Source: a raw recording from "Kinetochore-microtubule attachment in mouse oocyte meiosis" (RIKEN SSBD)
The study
The authors ask how the stability of kinetochore-microtubule attachments is regulated in space and time during meiosis I in mouse oocytes, looking at kinases and phosphatases that act on kinetochores.

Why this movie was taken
It is one of a set of recordings of oocytes expressing different PP2A regulatory subunits (B56, B55 or PR72), each fused to three mEGFPs, so their localisation can be compared. This oocyte expresses B56 (by the folder name); no other treatment is recorded. Left panel: fluorescence, with the B56 fusion in green and H2B-mCherry (chromosomes) in magenta, a maximum projection of 17 confocal planes 1.5 µm apart, so depth is lost. Right panel: transmitted light, middle plane only. 64 frames about 15 min apart, 0 to 945.9 min; 0.068 µm per pixel, field 30 µm. The stage at the first frame is not recorded. Three frames are missing and black. Whole-field jumps are probably microscope re-centring. Images are smoothed, gamma 0.8, with one fixed contrast per channel for this movie, so a weak channel can show mostly background; bleaching is uncorrected. The recording was not chosen for what it shows and may be uneventful.

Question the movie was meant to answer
Where is the B56 fusion in the oocyte relative to the chromosomes, and does this change over time?

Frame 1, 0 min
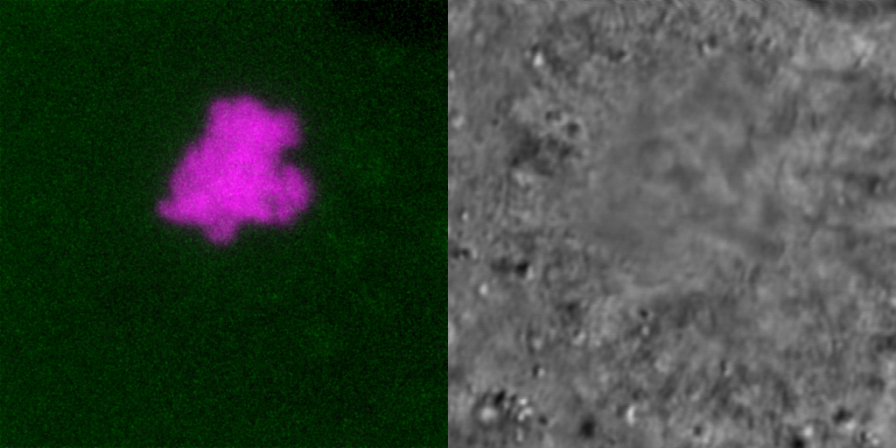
This mouse oocyte is in meiosis I, when its 20 bivalents (homologous pairs joined by crossovers and cohesion) must be attached to a spindle and separated. A mouse oocyte lacks centrioles, so many microtubule-organising centres build the spindle around the chromosomes over several hours. In other work, Aurora B/C kinases destabilise kinetochore-microtubule attachments, allowing errors to be corrected, while PP2A-B56 opposes them; BubR1 brings it to kinetochores and Sgo2 to the neighbouring centromeres (PMC7072534). B56 is the subunit that directs PP2A to its targets, so the experiment asks whether its fusion gathers at kinetochores, and when.

The bivalents are now condensed and crowded into one lobed H2B-mCherry mass about 10 µm across, with individual bivalents hard to tell apart in the projection. They form neither a metaphase plate nor two separating sets. A smooth zone largely free of granules surrounds them, with no clear nuclear envelope or nucleolus, so the oocyte has probably passed nuclear envelope breakdown and is in early prometaphase I. The spindle is unlabelled, so its assembly is inferred.

B56 is faint and diffuse through the cytoplasm and is not excluded from the chromosome region, as it would be from an intact nucleus, which supports envelope breakdown. It forms no points on the chromatin; a pool too weak to rise above this diffuse signal cannot be excluded.

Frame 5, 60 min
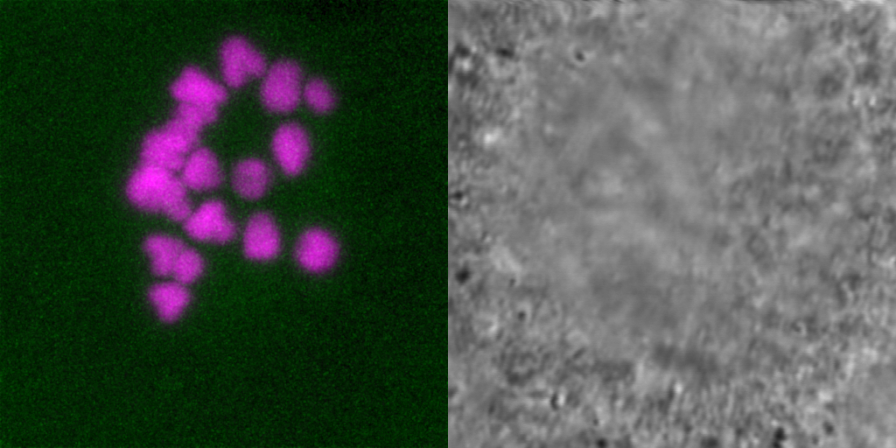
The bivalents have separated from one another and moved outward, probably carried by a growing mass of microtubules. By 45 min the cluster has loosened, with single bivalents standing apart, and by 60 min the spread reaches about 14 by 19 µm and partly rings a chromosome-free space. In other mouse oocytes, motors on chromosome arms and early, mostly lateral kinetochore contacts move bivalents to the spindle surface, forming a "prometaphase belt". This arrangement could be such a belt, although the projection hides depth. The granule-free zone now has a faint fibrous texture, consistent with spindle assembly, which supports the earlier reading of prometaphase I.

The bivalents remain compact and mostly rounded, about 2–3 µm across, with no clear axial stretching. Most are therefore probably not yet pulled firmly toward opposite poles.

B56 stays diffuse, slightly stronger in the granule-free zone around the bivalents than in the granular cytoplasm, probably because organelles there leave less room for it. It forms no points, even on isolated bivalents, so any kinetochore pool is below detection here.

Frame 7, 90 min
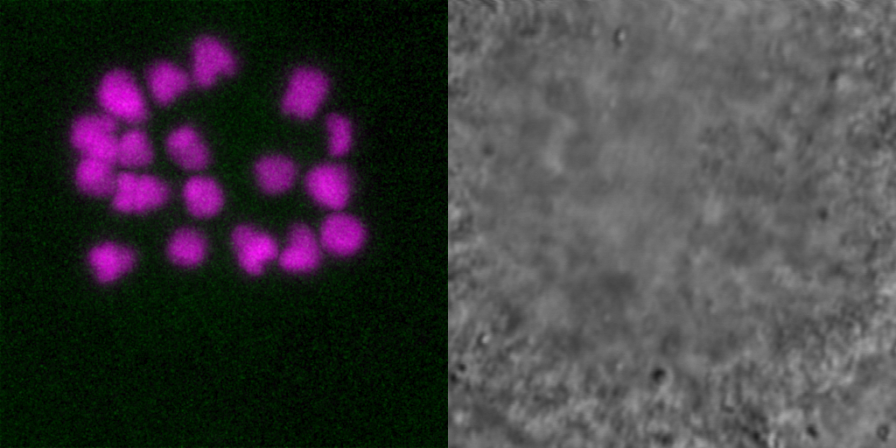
The bivalents keep dispersing, probably as the microtubule mass beneath them grows and they slide over its surface. Between 60 and 90 min the crowded side loosens, so that about 18 bodies can now be told apart, close to the expected 20 bivalents. The set widens from about 14 to 20 µm while its other dimension shrinks slightly to about 17 µm. Rotation of the whole group could contribute, but the new gaps between neighbours argue for real separation. The ring with a sparse interior fits bivalents on a ball-like or early spindle surface, with no plate yet.

Several bivalents show notches or two lobes, but they remain compact and variably oriented, so there is still no sign of sustained pulling toward two poles.

B56 still forms no points on bivalents and stays slightly stronger in the granule-free zone. Its diffuse signal drops by 90 min, but the transmitted light dims with it, so illumination or optics is the likely cause and the drop does not indicate loss of the protein.

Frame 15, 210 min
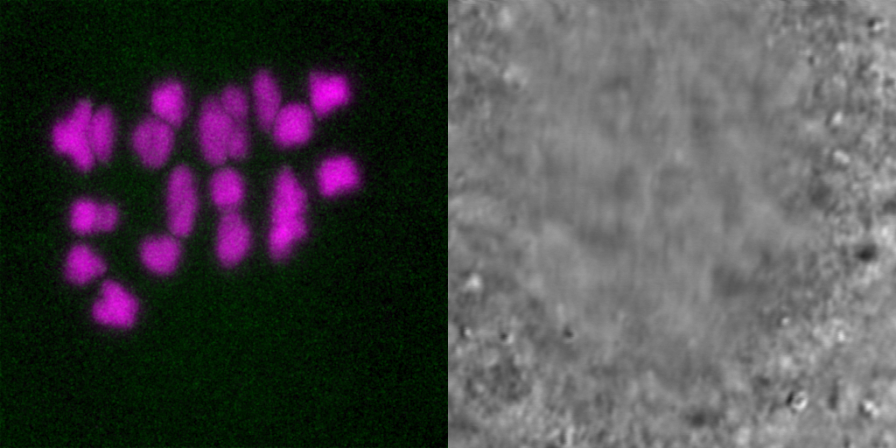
The spindle has probably become bipolar, and some bivalents are now being pulled along its axis. From 135 to 165 min the bivalents encircle an almost empty centre, a clearer version of the belt-like ring. By 195 min the ring is gone: bivalents lie across its middle and several have lengthened in nearly the same direction, the clearest to about 5 by 2 µm at 210 min. Fine striations running the same way appear in the transmitted light, so the shared axis is probably the spindle's. Rotation of the ring could explain the new arrangement and part of the lengthening.

Many bivalents remain compact or tilted and the set still spans about 18 µm along that axis, so there is no metaphase plate. Attachments are probably mixed and still being corrected.

Diffuse B56 rises and falls with the transmitted light, so these swings are probably optical. It stays stronger in the granule-free spindle zone. A few faint B56 points lie on or beside bivalents at 195–210 min, but they barely exceed those in the surrounding cytoplasm, so kinetochore binding is suggested, not established, as the first bivalents stretch.

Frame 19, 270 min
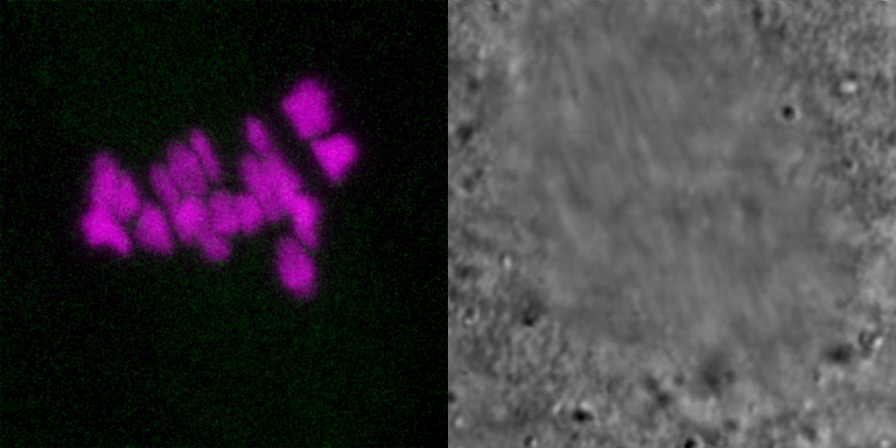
Most bivalents are now congressing toward the spindle equator, and a loose metaphase plate is starting to form. Their spread along the spindle axis falls from about 18 µm to roughly 9–10 µm, apart from a straggler toward one pole. Outlying bivalents near the other edge draw in between 240 and 270 min. Many bivalents are slender and lie parallel to the clearer transmitted-light striations, nearly at right angles to the band. This supports a bipolar spindle with opposing pulls on homologous kinetochores, while polar ejection forces on chromosome arms probably help centre them. Bivalents and striations tilt together by about 20°, so the whole spindle has probably rotated.

Congression is incomplete: two blocky bivalents sit at the band's edge and may lack balanced attachments, though end-on views could look similar.

B56 now forms faint points on the bivalents, two to three times more than chance would place there. Many lie near bivalent edges or tips, as expected for kinetochores or centromeres, although neither is labelled. Phosphatase therefore begins to gather there as bivalents stretch and align, when it could help stabilise attachments; the movie does not test that effect.

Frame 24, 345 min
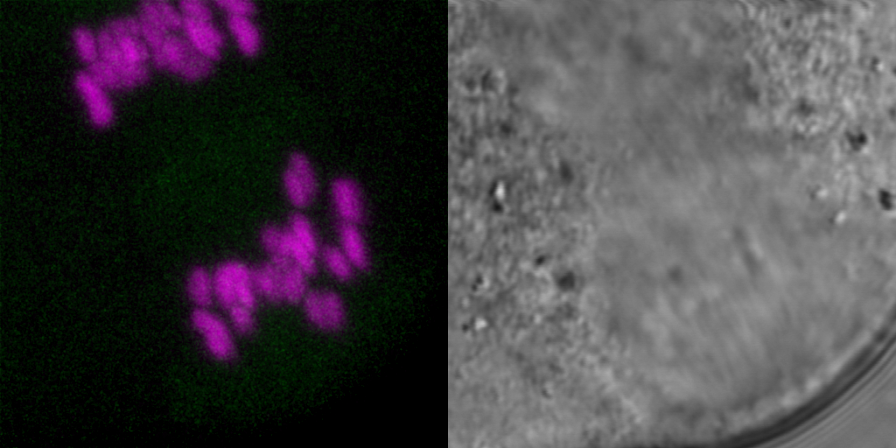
The oocyte has entered anaphase I: homologous chromosomes have separated within the 15 min after 330 min. Until then congression continued, the straggler rejoining the band by 300 min and stretched bivalents packing into a tighter plate by 330 min, though at least one blocky bivalent still lay beyond its edge. At 345 min two sets stand about 17 µm apart, one cut off by the field. From other work, APC/C activation frees separase to cleave arm cohesin. The off-plate bivalent fits the permissive oocyte checkpoint, but could have aligned between frames.

The set nearer the cortex is ragged, with one or two chromosomes trailing. Its position, and the granule-free cytoplasm reaching toward the cortex, suggest it will enter the polar body; re-centring prevents measuring spindle migration.

B56 is clearest on the bivalents at 285–330 min, with roughly 16–20 faint points per frame and almost none nearby. They lie farther from the plate's midline than most chromatin, often near bivalent ends, as kinetochores should. At 345 min few remain, so B56 has largely left or fallen below detection as homologues part. Diffuse B56 fills the granule-free zone between the sets and toward the cortex, with no distinct central-spindle pool yet. From other work, Sgo2-bound PP2A-B56 protects centromeric cohesin at this step (PMC7072534), so a weak pool probably remains.

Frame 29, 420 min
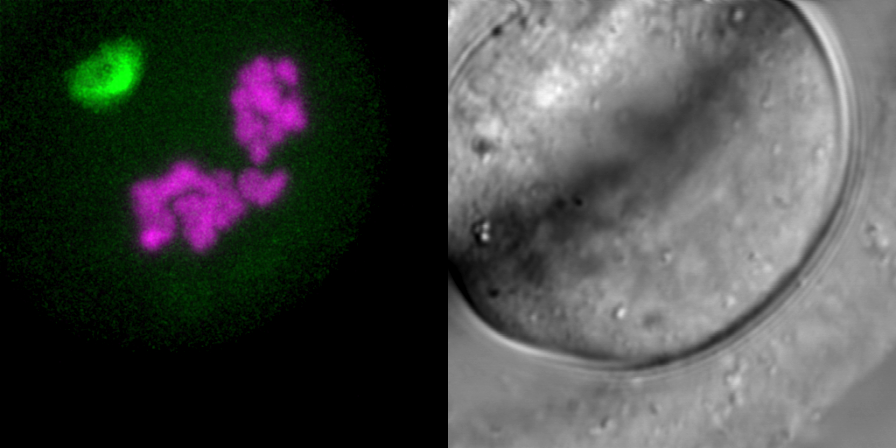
The oocyte has completed anaphase I and is extruding its first polar body. By 360 min the two sets stand roughly 30 µm apart and a deep furrow lies between the granular egg and a smoother, smaller cell, confirming which set was destined for the polar body. The field then follows that set; the egg's chromosomes have left view by 405 min.

B56 now shows by far its strongest accumulation: an oval 4–5 µm across at the furrow by 360 min, much brighter by 375 min and dim-centred by 420 min. Its place and timing fit the midbody, the compacted central spindle. In other cells, B56 binds central-spindle proteins such as KIF4A (PMC7108865), which could recruit it here; overexpression may contribute. The faint points seen on the aligned bivalents are not detectable on either chromosome set, so B56 has moved, at least in bulk, from chromosomes to the division site.

The polar-body chromosomes spread into a broad ring by 390 min, then clump by 405 min and form two main groups by 420 min. They remain condensed, without visible nuclear re-formation. Residual microtubules may be rearranging them, although rotation could alter the projection.

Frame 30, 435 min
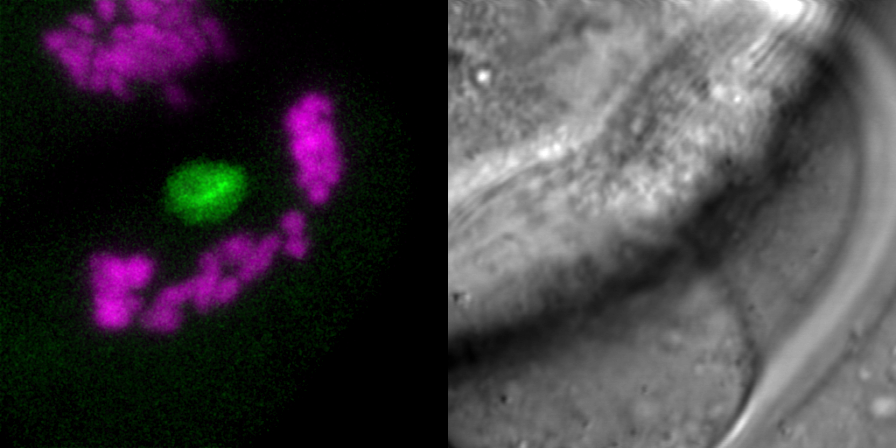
The egg and its polar body remain linked by a B56-marked midbody. The egg's chromosomes are back in view and still condensed, many of them distinct, in a cluster at least 12 µm across. This fits an oocyte passing straight into meiosis II without re-forming a nucleus; from other work, renewed CDK1 activity drives this. A meiosis II spindle may be assembling, but no plate is evident and the cluster is cut off by the field.

B56 still fills an oval about 5 by 4 µm between the two sets, supporting the midbody reading. It is dimmer and its dim centre has gone; tilting of a ring- or disc-like structure could explain the filling, so protein loss is not established.

The polar-body chromosomes extend from two groups into an arc about 20 µm long, partly curved around the midbody. Residual microtubules or cell-shape change could spread them, although rotation probably contributes. Neither set shows kinetochore B56 foci.

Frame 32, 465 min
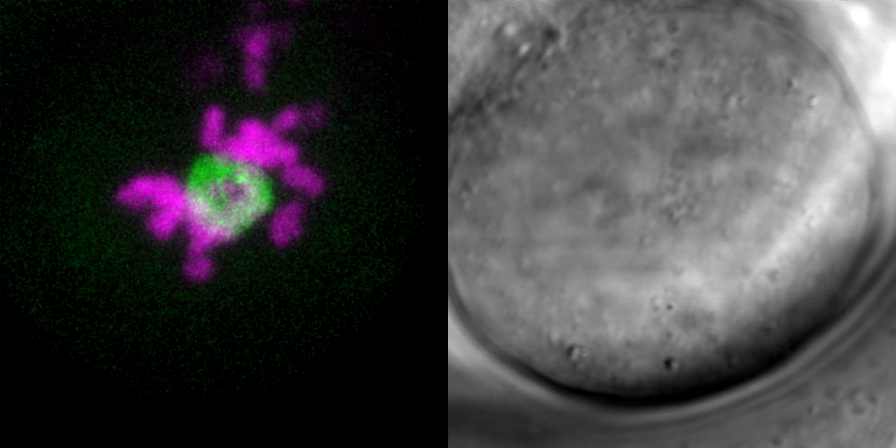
The B56-marked midbody persists and is now seen more nearly end-on. Its oval outline rounds up to about 5.8 µm, and a dim centre reappears at 450–465 min, favouring a ring or disc tilting over the loss of protein considered earlier. The polar body's outline changes over the same interval from a crescent beside the egg to a smooth, rounded cell, which fits the pair rolling, although refocusing may contribute.

The polar-body chromosomes no longer form a long arc but a rosette about 14 by 12 µm around and over the midbody, with several rod-like ones pointing outward. Turning the axis toward the viewer could produce much of this; residual midbody microtubules may also hold or draw them there. H2B overlaps the B56 ring in projection, which does not show that B56 binds chromatin.

The egg's chromosomes are separate, condensed bodies at 450 min, still without a nucleus, but mostly leave view by 465 min. B56 forms no kinetochore foci.

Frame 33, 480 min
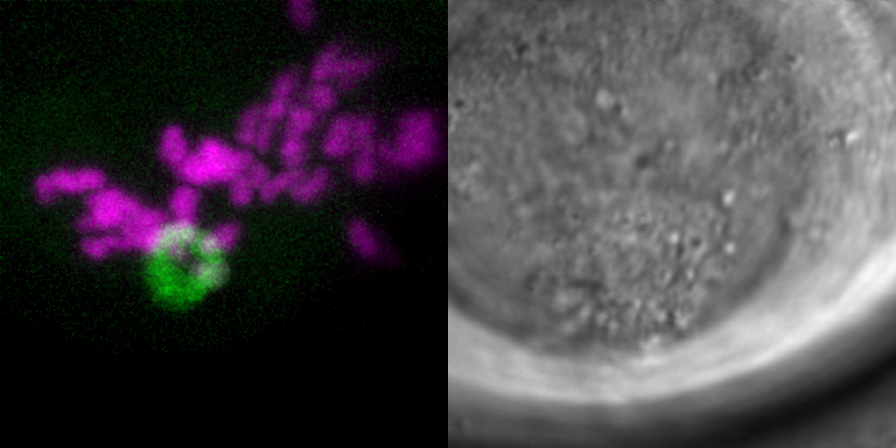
The egg and polar body still share a B56-marked midbody, while the egg's chromosomes remain condensed and unaligned, as expected before a meiosis II plate forms. About 20 small, dimmer bodies, several paired or two-lobed, now lie beside the brighter polar-body clumps and are probably the egg's dyads (sister chromatids still joined). They probably came back into view through refocusing or rolling of the cells, since the mid-plane now cuts granular egg cytoplasm instead of the smooth polar body. No nucleus or ordered plate is evident, and one outlying body cannot be assigned to either set.

The polar-body chromosomes no longer surround the midbody but lie mostly to one side. Because the B56 ring stays nearly round, about 5.5 µm across with a dim centre, a modest tilt could offset chromosomes at another depth, but real movement away from the midbody is also possible.

B56 still marks the midbody, with no kinetochore or centromere foci on either set.

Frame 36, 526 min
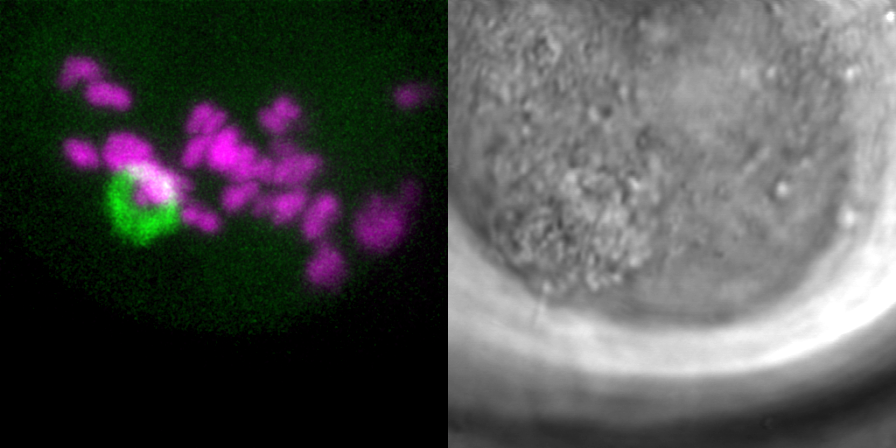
The egg and polar body remain linked by the B56-marked midbody, and probably roll together as a pair. Between 480 and 526 min the far-left chromosome pair, the brighter central clump and the small body beside the midbody all swing the same way around it, by roughly 30–50°. Most of this rearrangement is therefore probably rotation of the cells, not independent chromosome movement. Some neighbours also loosen, so residual microtubules may still shift individual chromosomes.

The chromosomes stay condensed, without nuclear re-formation or a meiosis II plate. By 526 min only about 20 bodies or clumps can be told apart, and similar brightness makes it harder to assign them to egg or polar body; part of the egg set has probably left the imaged volume.

B56 still forms a midbody ring about 5 µm across. The overlap with chromatin on its upper side grows, probably through projection. Diffuse cytoplasmic B56 rises, but the transmitted light brightens with it, so the cause is probably optical. No kinetochore foci appear.

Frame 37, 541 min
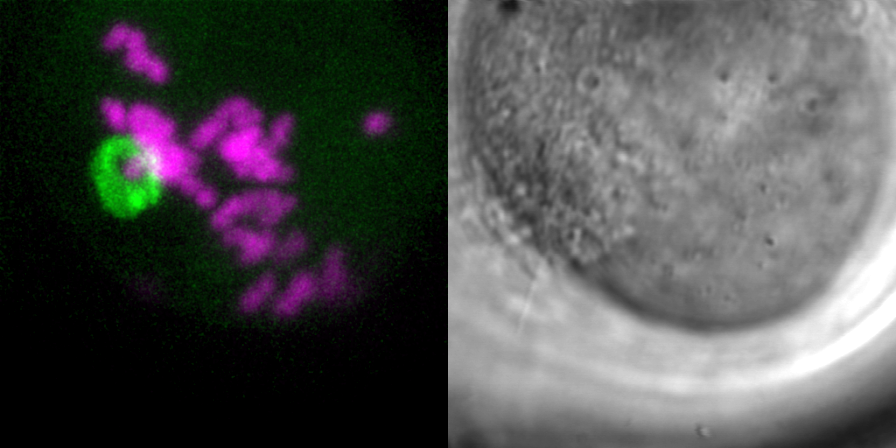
The egg and polar body remain joined by the B56-marked midbody and are probably still rolling as a pair. The detached chromosome pair, the clump touching the ring and the more distant chromosomes all swing clockwise around it. Those nearest move about 40° and the far ones only 10–25°, so this is not purely a rigid in-plane turn: tilting, or real movement near the midbody, probably adds to it.

The chromosomes stay condensed. Many now look like rods, some joining into arcs, perhaps because they are seen more from the side. No nucleus or meiosis II plate is visible, which says little about the egg's progress while the two sets cannot be separated with confidence.

B56 now forms a more complete ring, about 4.6 by 5.6 µm. Its chromatin overlap has moved round to one side, as rotation and projection predict, although nearby residual microtubules could tether some chromosomes. One brighter spot on the ring coincides with no chromosome. Kinetochore foci are still absent.

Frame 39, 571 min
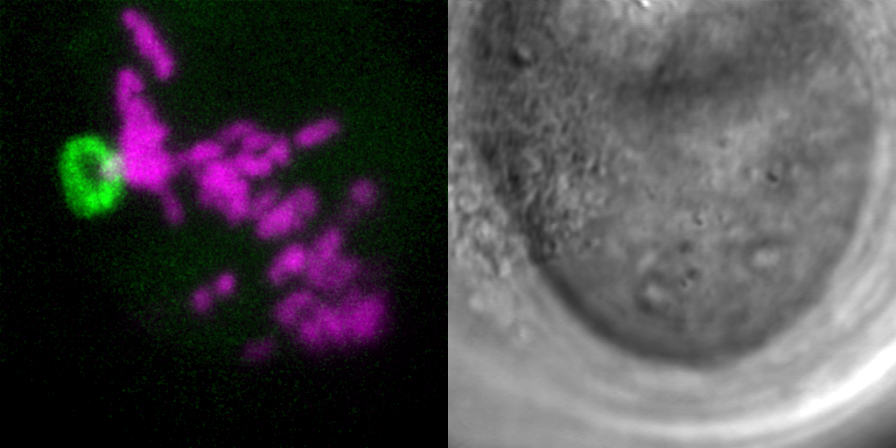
The egg and polar body remain linked by the B56-marked midbody, whose division axis is probably turning more side-on. The ring narrows to about 4.1 by 5.4 µm, mainly along the line toward the chromosomes, while the bright chromatin clump slides off it, leaving only a small overlap. A tilting ring or disc predicts both changes, which supports projection over B56 binding to chromatin. The clump, the detached pair and a distant body also move another 15–25° clockwise around it, so the pair probably continues to roll.

The chromosomes remain condensed, with no nucleus or meiosis II plate. Dimmer bodies appear far from the midbody, including a group about 7 µm across by 571 min. They may have entered the imaged volume or been moved by residual microtubules. Whether they belong to egg or polar body is unclear.

The brighter spot on the ring does not persist, so it was no stable B56 domain. Kinetochore foci remain absent, even on well-isolated chromosomes.

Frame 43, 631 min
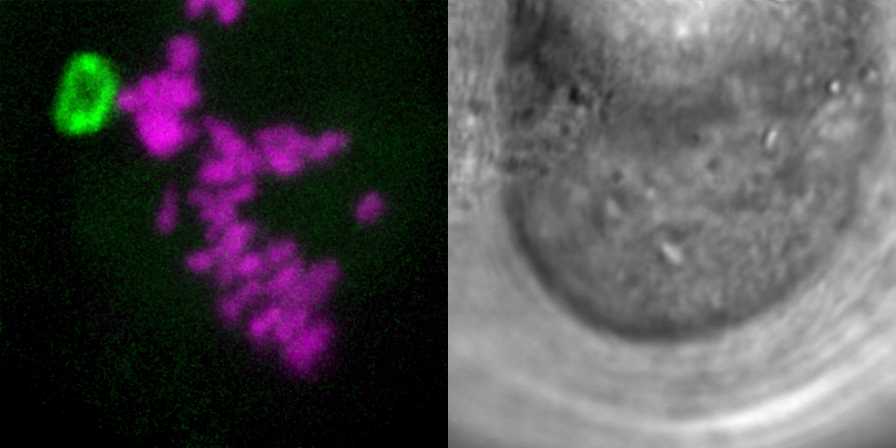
The egg and polar body remain joined by the B56-marked midbody and probably keep rolling as a pair. The chromatin clump and the detached pair swing another 30–40° clockwise around the ring, the distant group about 20°, and the ring's own long axis turns the same way. Its size holds near 4 by 5.5 µm with a dim centre, so B56 stays stably in the midbody.

The clump also draws slightly away. Its overlap with the ring shrinks until, at 631 min, only a narrow chromatin projection reaches the ring's edge. This further supports projection over B56 binding chromatin there; residual microtubules could tether the projection, but this is a guess.

The dimmer, distant bodies, loosely spread at 571–601 min, form a longer, narrower trail by 631 min. A spindle could be gathering them, but tilting explains it equally well, and bodies still enter and leave the imaged volume. There is no convincing meiosis II plate or nucleus. Discrete kinetochore foci remain absent, but some distant bodies may carry a trace more diffuse B56 than the cytoplasm around them, at the limit of detection, while the clump beside the midbody does not.

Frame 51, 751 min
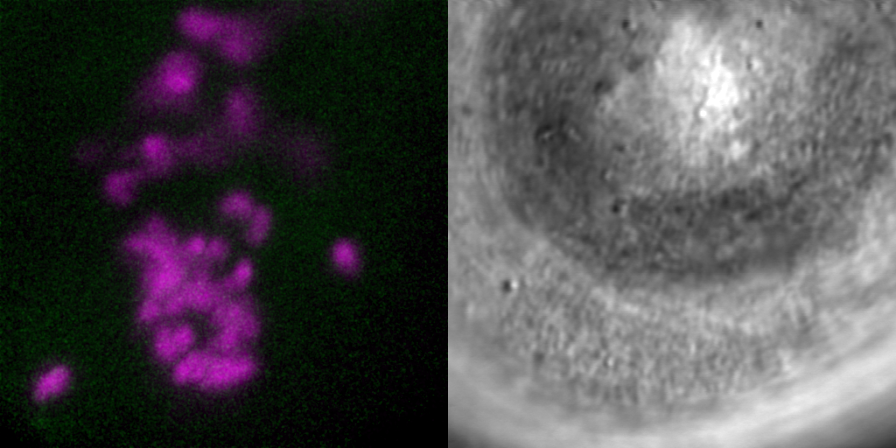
The egg has probably built a meiosis II spindle and is gathering its dyads toward an equator. By 676 min the trail has split: the group far from the midbody parts from the chromosomes nearer it, and by 736 min it packs into a band about 11 µm long and mostly 5–6 µm wide, with several dyads lying across it. Separate dyads flank both sides, as expected if some remain nearer the poles while others congress.

B56 now distinguishes the two sets. From about 676 min a faint signal coats the distant group and most of its flanking bodies, while the chromosomes nearer the midbody show none. Because those are as bright in H2B, leakage between channels cannot explain it. This supports assigning the distant group to the egg and favours spindle gathering over the tilt considered at 631 min. PP2A-B56 is thus probably recruited to the egg's meiosis II chromosomes but not to those of the polar body; different CDK1 activity in the two cells is one possible cause.

At 751 min the band is broader, about 9 µm with a gap inside, so alignment is incomplete or the spindle has tilted. The presumed polar-body chromosomes fade and blur by 736 min, probably leaving the imaged depth. The B56-marked midbody stays bright until it exits the field around 706 min, so its absence is not protein loss.

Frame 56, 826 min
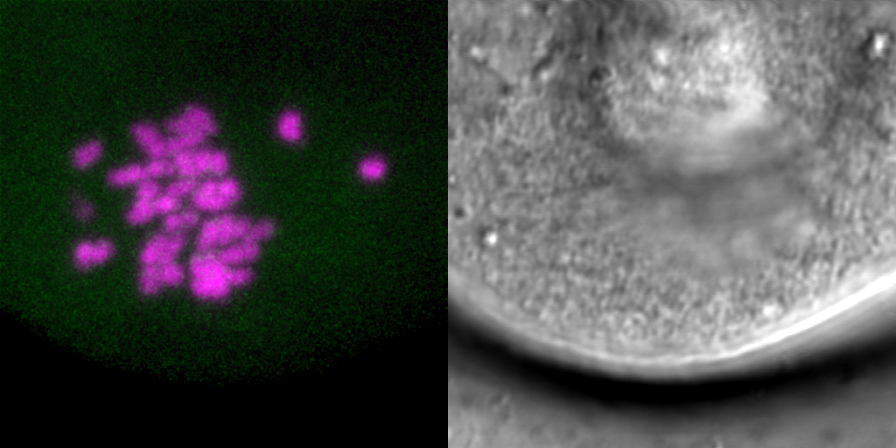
The egg is still trying to align its dyads on a meiosis II spindle, and congression remains incomplete. The main group stays together as a broad band, about 13 µm long at 826 min, with many dyads lying across it, as expected for opposing pulls along one axis. Its width goes from narrow at 766 min to about 10 µm at 781–796 min, then narrower again, so tilting probably explains much of the variation.

Several bodies stay outside the band on both flanks, about 19 µm apart along the axis at 826 min. They carry B56 as the band does, whereas the presumed polar-body chromosomes, sharp again at 766 min, do not, so they are probably egg dyads or single chromatids without balanced attachments. In other mouse eggs, congression in meiosis II takes about 70 min and is over within a few hours of anaphase I (PMC6680117), so this is slow. B56 overexpression or culture stress might contribute, but this movie cannot test that.

By 826 min B56 clearly coats the dyads and forms brighter streaks within the band, probably at centromeres or kinetochores, which are unlabelled. Diffuse B56 and H2B both brighten as the egg cortex comes into sharp focus, so part of the gain is optical, but B56 on chromatin still exceeds the cytoplasm beside it. PP2A could there protect centromeric cohesin or stabilise attachments.

